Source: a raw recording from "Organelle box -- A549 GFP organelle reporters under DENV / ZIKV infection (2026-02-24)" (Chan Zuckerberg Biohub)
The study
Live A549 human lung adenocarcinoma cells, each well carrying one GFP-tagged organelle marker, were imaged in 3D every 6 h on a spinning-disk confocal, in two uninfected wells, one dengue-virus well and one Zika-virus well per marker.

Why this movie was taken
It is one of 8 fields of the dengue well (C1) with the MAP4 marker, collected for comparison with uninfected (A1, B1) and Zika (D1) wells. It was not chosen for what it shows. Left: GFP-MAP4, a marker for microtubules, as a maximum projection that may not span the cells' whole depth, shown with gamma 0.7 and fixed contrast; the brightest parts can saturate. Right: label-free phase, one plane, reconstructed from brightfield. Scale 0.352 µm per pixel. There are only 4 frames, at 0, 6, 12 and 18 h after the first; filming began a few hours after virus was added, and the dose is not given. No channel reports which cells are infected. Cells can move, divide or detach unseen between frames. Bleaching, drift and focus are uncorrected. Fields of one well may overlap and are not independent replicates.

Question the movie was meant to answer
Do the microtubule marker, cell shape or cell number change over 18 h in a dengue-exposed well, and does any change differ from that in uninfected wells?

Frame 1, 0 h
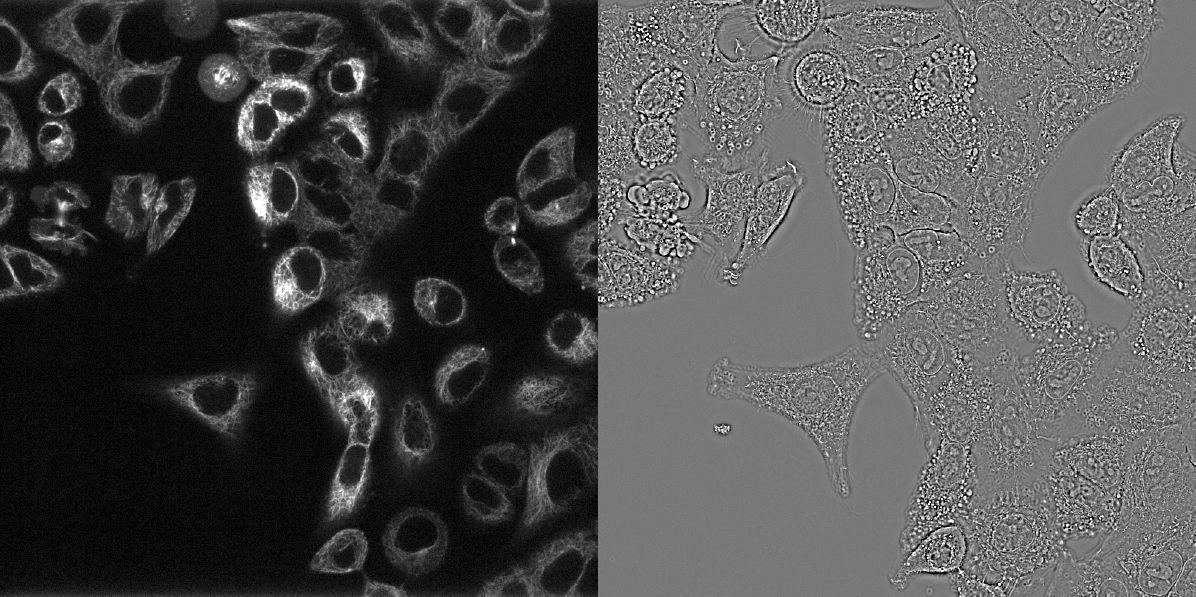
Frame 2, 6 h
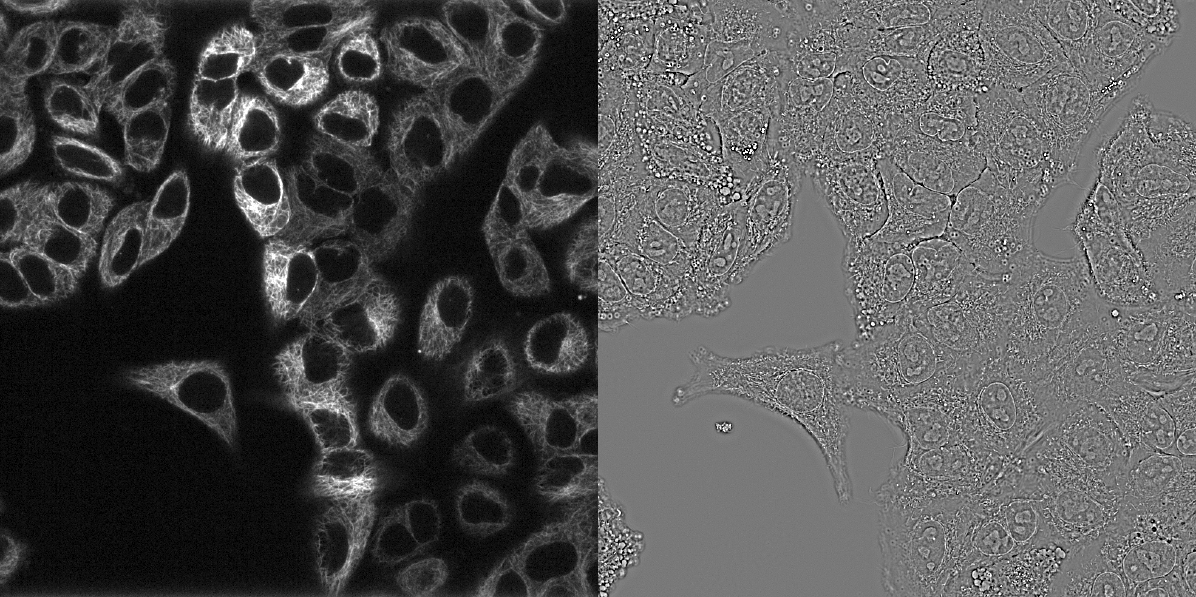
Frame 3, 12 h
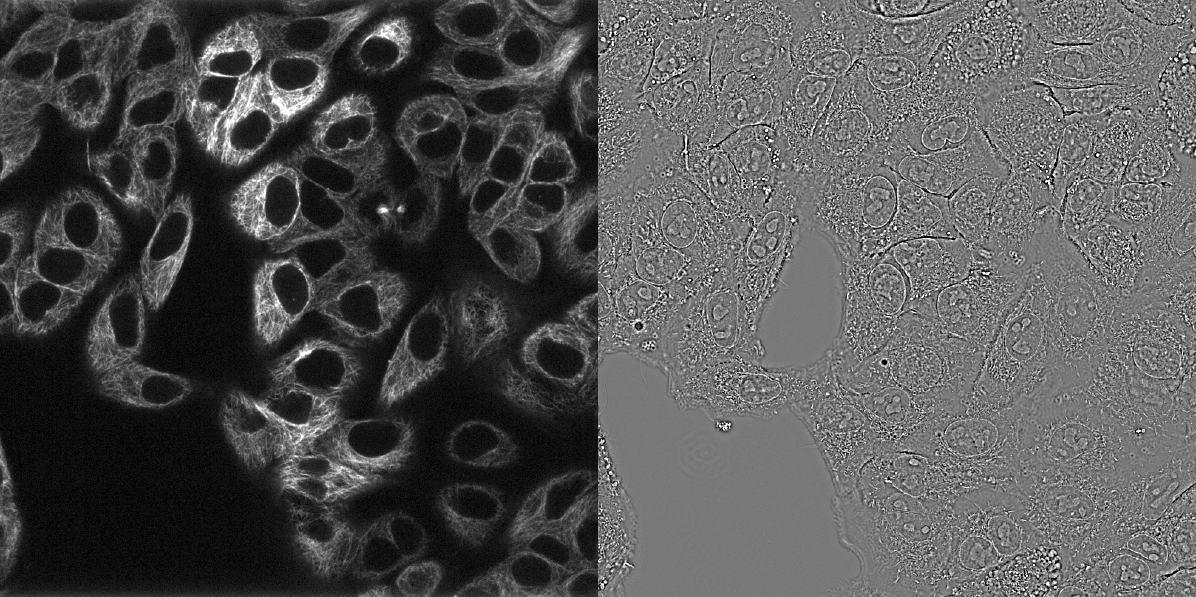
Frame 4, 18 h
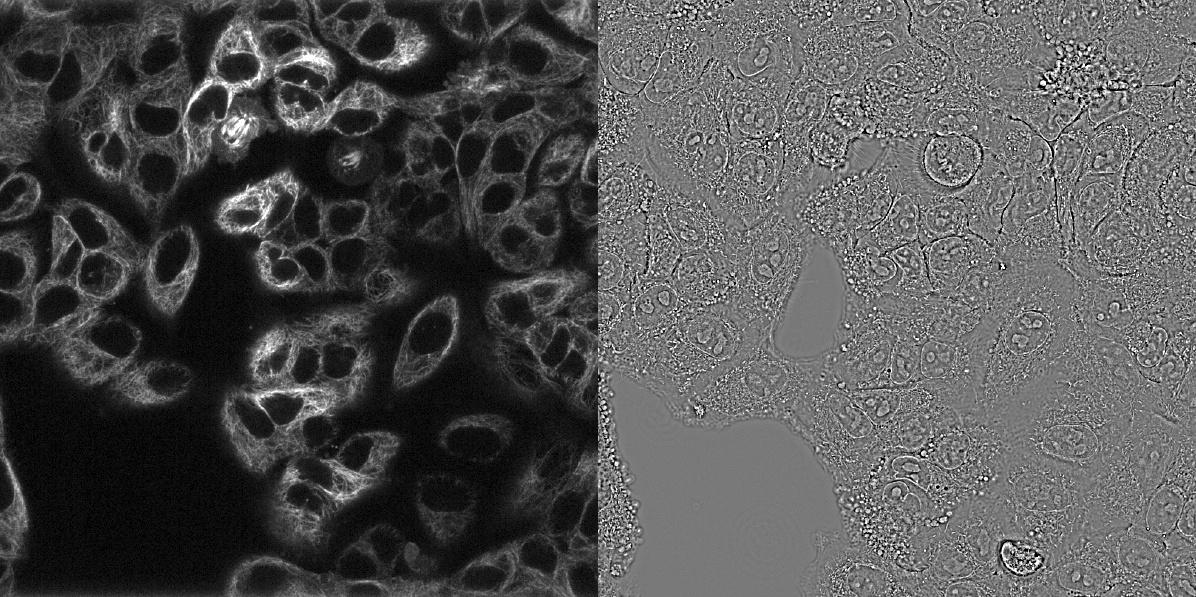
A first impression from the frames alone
A granule-packed cell at 6 and 12 h occupies almost the same spot as the refractile body at 18 h. Seen: phase shows a cell or patch full of coarse refractile granules here at 6 and 12 h. At 18 h a compact refractile body with smooth, filament-free MAP4 signal lies at nearly the same place. The notes treat granular cells and the refractile body separately. Inference: one cell may stay granular for at least 6 h, then lose its filamentous array and shrink as it dies, so granularity could be an early sign of failure. Vacuolation, lipid loading or stress could produce it, with or without dengue. A dead cell drifting onto the spot, or unrelated neighbours, would look the same at 6 h sampling.

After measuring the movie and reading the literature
A granular cell probably died in place
One small, granule-packed cell in a dengue-exposed dish was probably replaced by its own dead remains between 12 and 18 hours, but 24 of 25 granular patches checked across dengue, Zika and uninfected wells, this one being the exception, still held living-looking cells six hours later, so granules alone gave no warning of death.

What cannot be tested comes first: with frames 6 h apart and no death dye, neither 'same cell' nor 'death' is shown, and with no infection marker dengue's part is untested.

The sighting itself holds, for one cell. At 6 and 12 h a coarse-granular cell sits at the lower edge of the field beside a dim two-nucleus neighbour; at 18 h a sharply outlined refractile body, still containing granules, lies close by. The MAP4 centre moved about 7 µm between 12 and 18 h, but about 13 µm relative to that neighbour, so 'same spot' is looser than it looks. About 58% of the integrated MAP4 signal went, measured in approximate ellipses on a cell clipped by the edge. The body looks smooth, but texture numbers give only weak support.

I put death close to where the cell stood at 65%. The chief rival is that it left across the edge and a dead body arrived; a body of unclear origin in DENV_7 makes this real, and no opened field overlaps the edge.

The larger idea, granularity as an early sign of failure, came out against. Granular cells occur in all five other movies, including both uninfected ones and Zika. Of 25 granular interphase patch-intervals, 24 still held a filamentous array 6 h later; the exception is the target. Of 54 random non-granular points, none was replaced by such a body, though one was vacated with debris. One in 25 against none in 54 is no difference, and the single case prompted the search. Scoring was unblinded and cells are not independent, so a small excess risk remains possible. In this same field two strongly granular cells at 0 h became flat and were present at 18 h.

One other case resembles the target: a rounded DENV_1 cell with concentric MAP4 rings is followed by a fragmented, filament-poor body. A Zika-well cell with MAP4 across its centre survived 12 h, so the shape is not specific.

Image formation: the projection may miss depth and phase is one plane, so overlap of two cells, or granules going out of plane, could imitate part of this. Gamma was undone before measuring and the body is not saturated. Nothing is averaged over time, but the field edge clips the cell, and bleaching and focus are uncorrected; MAP4 across the whole field changed little from 12 to 18 h (mean grey 45.0 to 44.0), so bleaching does not explain the loss.

Slow apoptosis with concentric microtubules (PMC5713361) and mostly reversible vacuolation in virus-exposed cells (PMC11581322) are already described. What is left is one ordinary, probable cell death.

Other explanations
1) The granular cell left across the lower edge and a dead body arrived: about 23%. For: edge-cut cell, 13 µm relative displacement, flat bright cells along that edge at 18 h, and a DENV_7 body with little MAP4 over a place held at 12 h by a flat non-granular cell. Against: matching granular content, no free body nearby at 12 h. No opened field overlaps this edge (best match 0.45, self-match 1.0), so it cannot be settled. 2) Two overlapping cells, one granular and one dying: about 9%; the granular patch is wider than the MAP4 oval. 3) Live rounding or mitosis: about 3%; mitotic cells here show a bright spindle in a round cell, the body does not. Cause: dengue is untested; infected cells are unmarked, there is one dengue well, and breakdown also occurs in an uninfected well. Nature of the granules (lipid, lysosome, vacuole, surface bleb): untested.

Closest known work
Nearest opened: PMC5713361 (passages), a review in which slow, round-shaped apoptosis remodels microtubules concentrically over hours, while irregular-shaped apoptosis loses them early. Same: compact concentric array before breakdown. Differs: drug-induced, with death markers. PMC11581322 (opened, passages): BK polyomavirus vacuoles in renal cells are mostly transient, some vacuolated cells die first, and vacuolization had little impact on cell death. Same: most recover, some die. Differs: virus, cell type, identified endolysosomal vacuoles. PMC9267113 (opened, passages): drug-induced vacuolation and methuosis in A549; no virus. PMC2760139 (abstract only): dengue capsid on lipid droplets; granules here are unidentified. PMC2045667 (abstract only): dengue triggers the unfolded protein response in A549. Left as new: only one more unlabelled example, no new mechanism.

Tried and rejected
A bright-blob density filter missed the target. Automatic MAP4 masks merged the 6 and 12 h cell with neighbours. A refractility threshold also picked up living granular, dividing and cell-in-cell-like cells, so no automatic death rate is given. Edge-overlap search found no continuation of the field. Matched non-granular controls showed no difference. Smoothness of the body by texture is weak. Two further folders were present in the sandbox; I did not open them as movies or use them.

